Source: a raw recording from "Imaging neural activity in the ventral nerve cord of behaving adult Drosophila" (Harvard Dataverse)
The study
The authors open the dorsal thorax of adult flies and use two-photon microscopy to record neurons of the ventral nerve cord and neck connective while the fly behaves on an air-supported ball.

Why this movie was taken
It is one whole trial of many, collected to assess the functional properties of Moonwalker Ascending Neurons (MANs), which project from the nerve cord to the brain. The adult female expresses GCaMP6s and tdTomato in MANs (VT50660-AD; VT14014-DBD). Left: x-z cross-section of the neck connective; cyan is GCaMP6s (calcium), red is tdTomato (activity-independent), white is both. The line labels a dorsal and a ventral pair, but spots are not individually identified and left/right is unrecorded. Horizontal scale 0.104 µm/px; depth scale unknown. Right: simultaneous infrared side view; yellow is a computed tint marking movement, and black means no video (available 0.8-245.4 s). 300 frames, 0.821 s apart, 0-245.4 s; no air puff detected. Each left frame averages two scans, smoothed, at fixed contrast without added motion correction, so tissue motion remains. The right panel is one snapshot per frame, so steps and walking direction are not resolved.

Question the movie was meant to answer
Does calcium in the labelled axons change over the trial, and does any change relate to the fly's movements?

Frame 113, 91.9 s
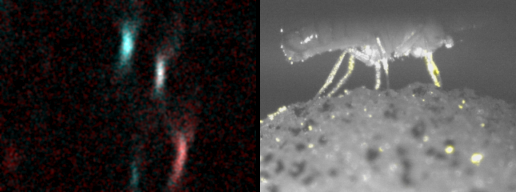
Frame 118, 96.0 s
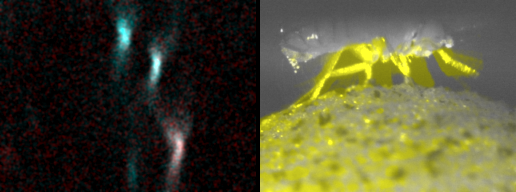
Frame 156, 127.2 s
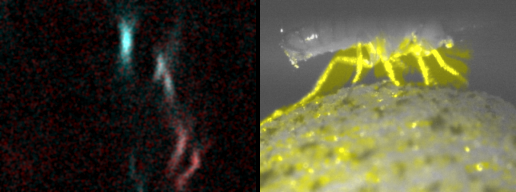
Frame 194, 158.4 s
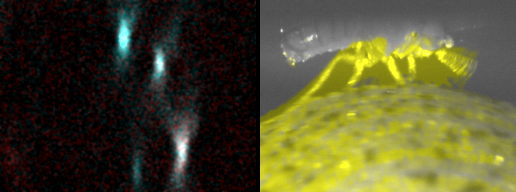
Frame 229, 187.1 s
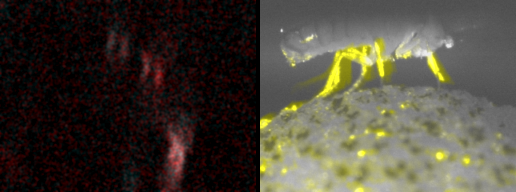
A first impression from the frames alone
Opposite calcium changes in different MAN axons during one movement bout. Seen: from about 143.6 to 147.7 s the deep axon more than doubles its GCaMP6s share and holds it, while the shallow and middle axons fall toward rest with the legs still moving. The contact sheet agrees: at 139.5 s the upper axons are GCaMP6s-rich and the deep one is tdTomato-rich, and at 146.9 s this is reversed. The same happens from 239.6 to 244.6 s. Slow sensor decay cannot produce a rise, and tissue motion affects both reporters. Inference: the labelled dorsal and ventral pairs may carry different signals, such as direction, turning or load, rather than one common moonwalker signal.

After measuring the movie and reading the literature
Deep moonwalker-line axons often diverge from upper pair
In four walking flies, the two upper nerve fibres labelled by a "moonwalker" line brightened and dimmed almost in lockstep, while all six clearly visible deeper fibres followed them only loosely and sometimes rose while the upper pair fell; what the deeper fibres signal is not known.

What cannot be said comes first. The ball's velocity is not in these movies, my attempt to recover turning from ball streaks worked on synthetic images but was too noisy on real ones, and no line labelling one pair alone was available. So what the deep axons encode is untested, and their identity as the ventral moonwalker pair is inferred from depth.

What is seen is sound. Between frames 176 and 180 the deep axon's calcium ratio rises from 0.27 to 0.75 and holds, while the shallow ratio falls from 1.35 to about 0.9 and the middle from 0.64 to about 0.45. It recurs at frames 293-299. The activity-independent reporter stays in range, both colours stay superimposed, and a mask that follows the axon agrees. Slow sensor decay may explain the fall in the upper axons, so suppression is not shown; it cannot explain the deep rise.

The divergence is general in the movies I could open: 4 of 4 flies, 6 of 6 clear deep axons. The upper two axons correlate at 0.95-0.97, matching the authors' 0.96 for the dorsal pair. Deep axons correlate with them at about 0 to 0.6, and the difference excludes zero for all six. Poor signal is not the reason: the two halves of any one axon agree at 0.94-0.99. Opposite changes occur in 15-38 of 300 frames between deep and upper axons, against 0-2 between the upper axons and 0-2 between halves of a deep axon. Smoothing and scan averaging would blend axons, not separate them.

The first reader's reading needs narrowing. Opposition is a minority event; no deep-upper correlation is clearly negative, and on average all axons rise at movement onset and fall at its end. Nor is it one signal per pair: in the two flies with two clear deep axons, these correlate with each other at only 0.18 and 0.06, although the intervals reach about 0.45. One fly5 deep axon follows the upper pair fairly well (0.57-0.59) and the other not at all. Thus "partly independent" is the supported word.

The source paper analysed only the dorsal pair because it changed conspicuously; the deep axons here also change clearly. The nearest opened work, a screen by the same group that includes this line, reports synchronous and asynchronous ascending pairs, with turning as one cause of asynchrony. What remains new is the divergence within this line, provided it is not in that screen's figures and tables, which I could not view.

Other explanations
1. Measurement noise in deep axons lowers their correlation. Tested and rejected: same-axon halves r 0.94-0.99 and opposite in 0-2 frames. 1%. Halves share tissue motion, so this does not test motion.

2. Tissue motion or focus. For: axons appear doubled in many frames. Against: in the event deep red stays in range while deep G/R rises more than twofold, the motion-following mask agrees, and the upper axons keep r 0.95-0.97 through comparable motion. 3%.

3. Slow sensor decay in the upper axons. It can produce the falling half of the event, so suppression of the upper axons is not shown. It cannot produce the deep rise. Likely contributes (70%).

4. Another process or neuropil entering the deep region. For: a faint green-dominant process lies nearby in the main movie. Against: red unchanged, green-red overlap 0.89-0.95, same result after local-background subtraction. 3%.

5. Projection, averaging, display. Each frame averages two scans and is smoothed, and optics elongate spots in depth. This blends neighbours and would raise, not lower, correlations. Clipping was checked only in the deep axon at frames 294-300 (at most 1.6% of box). 2%.

6. Deep axons are not MANs. Not excluded (25%); changes the name only.

7. Air puffs. Main, fly3 and fly4 had none. In fly5 puff-aligned changes (0.16 and -0.15) lie inside the shuffled range.

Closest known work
Nearest: PMC10076225 (Chen 2023, opened, passages and one long section). Ascending-neuron screen that includes MAN-spGal4. Same: some ascending pairs are synchronous, others (turn ANs SS51046, eye-groom ANs) asynchronous; for turn ANs the left-right difference follows ball roll. MANs said to encode pushing and backward walking. Left as new: that deep axons of the MAN line diverge from the dorsal pair and, in two flies, from each other. Its Fig. 2, Fig. 5h, Extended Data Figs 7 and 9 and Supplementary Table 1 could not be viewed and might include this.

PMC6197219 (source, opened in part): same data and dorsal synchrony; also DNa01/A1 left-right r 0.53 +/- 0.17 related to turning. Ventral MANs not analysed in the passages read.

PMC7710706 (keyword passages opened): MDN targets including ascending neurons; no MAN dorsal-ventral activity found.

PMC12222017, PMC12324551 (keyword passages opened): connectomes; no MAN activity found.

Bidaye 2014, origin of the MAN work, was not opened.

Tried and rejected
- Turning from ball streaks. First estimator was degenerate: moving and still frames gave similar fits. It gave nominal relations with the upper pair (yaw r 0.43-0.50 in three movies; roll r -0.28, -0.57 and -0.29 in fly3, fly4 and fly5) but no deep axon passed p < 0.05; I do not interpret these. A normalised version passed a synthetic smear control (r 0.91 and 0.96) but had weak frame-to-frame continuity on real frames. It gave no relation in main, fly3 or fly4. In fly5, 3 of 40 tests in all were nominally significant (p 0.015-0.038), not corrected and about what chance gives. Turning neither supported nor excluded.
- Deep-deep antagonism: partial r -0.01 and 0.04; rejected. In the main movie the deep axon and the faint fourth process correlate positively (0.37), partial 0.11; not counted, because the faint process has red near background and lies at the frame edge.
- Fixed delay: best lags 0-2 frames with r still at most 0.65; a simple delay does not explain it.
- Movement onset and offset: on average deep and upper axons change the same way in main, fly4 and fly5, which goes against a strong functional split. Too few clear bouts in fly3.
- Puffs (fly5): no effect on deep or upper axons.

